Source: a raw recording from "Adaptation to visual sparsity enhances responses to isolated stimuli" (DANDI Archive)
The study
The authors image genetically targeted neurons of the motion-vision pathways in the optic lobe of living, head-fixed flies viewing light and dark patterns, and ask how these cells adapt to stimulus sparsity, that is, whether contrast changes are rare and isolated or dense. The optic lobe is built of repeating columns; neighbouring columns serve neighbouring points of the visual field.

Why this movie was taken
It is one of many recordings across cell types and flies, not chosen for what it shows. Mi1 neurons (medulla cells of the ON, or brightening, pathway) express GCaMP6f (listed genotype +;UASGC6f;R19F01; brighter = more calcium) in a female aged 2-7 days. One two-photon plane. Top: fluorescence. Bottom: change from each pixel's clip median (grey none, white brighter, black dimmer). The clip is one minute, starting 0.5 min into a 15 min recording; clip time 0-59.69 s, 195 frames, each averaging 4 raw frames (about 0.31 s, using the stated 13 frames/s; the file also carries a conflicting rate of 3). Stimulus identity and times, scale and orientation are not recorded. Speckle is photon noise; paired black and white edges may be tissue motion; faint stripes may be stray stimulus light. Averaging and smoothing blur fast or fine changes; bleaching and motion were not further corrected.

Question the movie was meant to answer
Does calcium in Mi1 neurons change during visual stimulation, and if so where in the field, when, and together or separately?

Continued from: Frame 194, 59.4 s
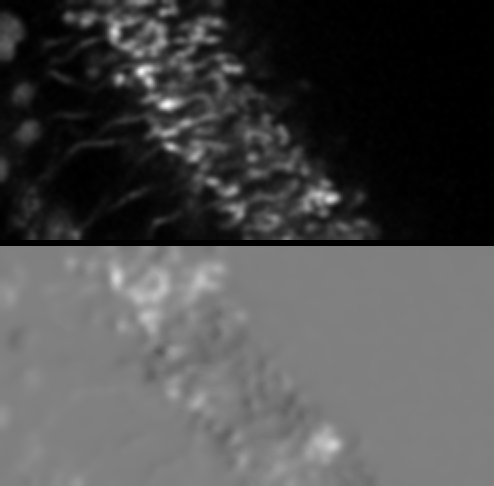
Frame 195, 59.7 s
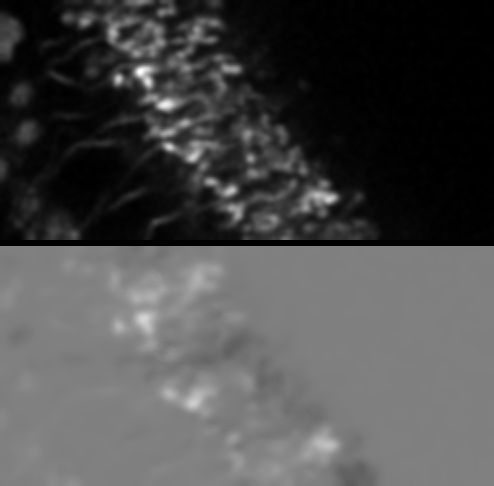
Mi1 neurons continue their patchy activity, with separate groups of outer arbors gaining calcium within about 0.3 s. The arbors just above the repeatedly dipping varicosity brighten, as does a mid-band cluster below it, while the top fades. The lower deep cluster stays raised, but its extreme-lower neighbours fall below median. Local contrasts reaching different columns could produce this, though outer and deep compartments may also differ in timing.

Somata and arbors have moved back slightly, and the varicosity's paired edges have largely gone, leaving it near median. The deep part of the upper-middle low persists without bright partners, favouring low calcium there.

Across this minute, then, Mi1 calcium changes both in local groups and in ten brief, ordered, near-band-wide rises about 6 s apart. The shared rises recur in a regular cycle, whereas the local patterns between them do not clearly repeat with it, so the two may be driven by different parts of the stimulus. Without stimulus times, neither can be tied to a particular pattern or to adaptation.

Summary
Mi1 carries brightening signals from L1 to T4 motion detectors. From other work, light reduces L1's inhibitory glutamate release, Mi1 depolarises and calcium enters, with GABA receptors also contributing (PMC6845231). Here, Mi1 arbors alternate between two states. Much of the time, small groups of neighbouring arbors gain or lose calcium separately, sometimes through the band's depth (42.8 s), with adjacent groups opposite (36.9, 42.8, 59.7 s). Ten brief, near-band-wide rises interrupt this, peaking near 3.1, 8.6, 15.1, 20.6, 27.1, 32.6, 39.1, 44.6, 51.1 and 56.6 s, that is, every 5.5 or 6.5 s. Two strong ones (about 65-80% above median) alternate with two weaker ones (about 25-40%). Most lose half their excess within about 0.6 s, as influx probably slows and calcium is cleared. Order alternates: the lower end peaks last near 3.1, 15.4, 27.1, 39.4 and 51.4 s, and leads near 8.3, 20.3, 32.3, 44.3 and 56.3 s. A slower climb to 25.8 s stands outside this series. The uppermost soma gains calcium in every rise, early or late with its own end of the band; other somata respond less consistently. Tissue shifts create paired edges, and focus probably changed around 13-19 s, but neither explains the broad rises.

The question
Yes for calcium change, place and timing; only indirectly for its cause. Mi1 calcium changes separately, in arbor groups that may be one or a few columns (0.6, 42.8, 59.7 s), and together across most of the band about every 6 s. The shared rises are ordered, not simultaneous: between 8.3 and 8.6 s, 32.3 and 32.6 s, and 56.3 and 56.6 s the lower half precedes the upper. The regular beat makes visual stimulation the likely driver, and another fly's Mi1 recording in this dataset shows rises about every 6.2 s. With no stimulus record I cannot confirm that light caused any event, nor assess adaptation to sparsity. Dips coinciding with displacement (17.2 s) are less reliable.

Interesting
1. The alternating order returns every 12 s and the strength pattern every 24 s. Strong rises repeat their spatial pattern closely after 24 s (27.1/51.1, 32.6/56.6 s), but 15.1 and 39.1 s do not match, and the local activity between rises does not clearly repeat. Edges sweeping in several directions, mixed with a non-repeating local stimulus, would fit but are unproven. Stimulus logs and correlation across all 15 minutes would test it.

2. The uppermost soma rises by up to two thirds, with or before the peak when the top leads (2.8, 26.8, 50.8 s) and after it when the lower end leads (8.9, 21.2, 32.9, 56.9 s). Somatic calcium may report the timing of its own column. Tracing that cell's neurite and mapping its receptive field would test it.

3. At 42.8 s one outer pair and the deep arbors opposite it light up between dimmed neighbours, as a column with a suppressive surround might. A patch of shared feedback or chance contrast could look alike, so confidence is low. Small flashed spots and single-cell labelling, read at both depths, would separate these. The same test would show whether the varicosity that outlasts its neighbours at 21.5 and 28.0 s is driven longer; its brightest moments exceed the display range here.

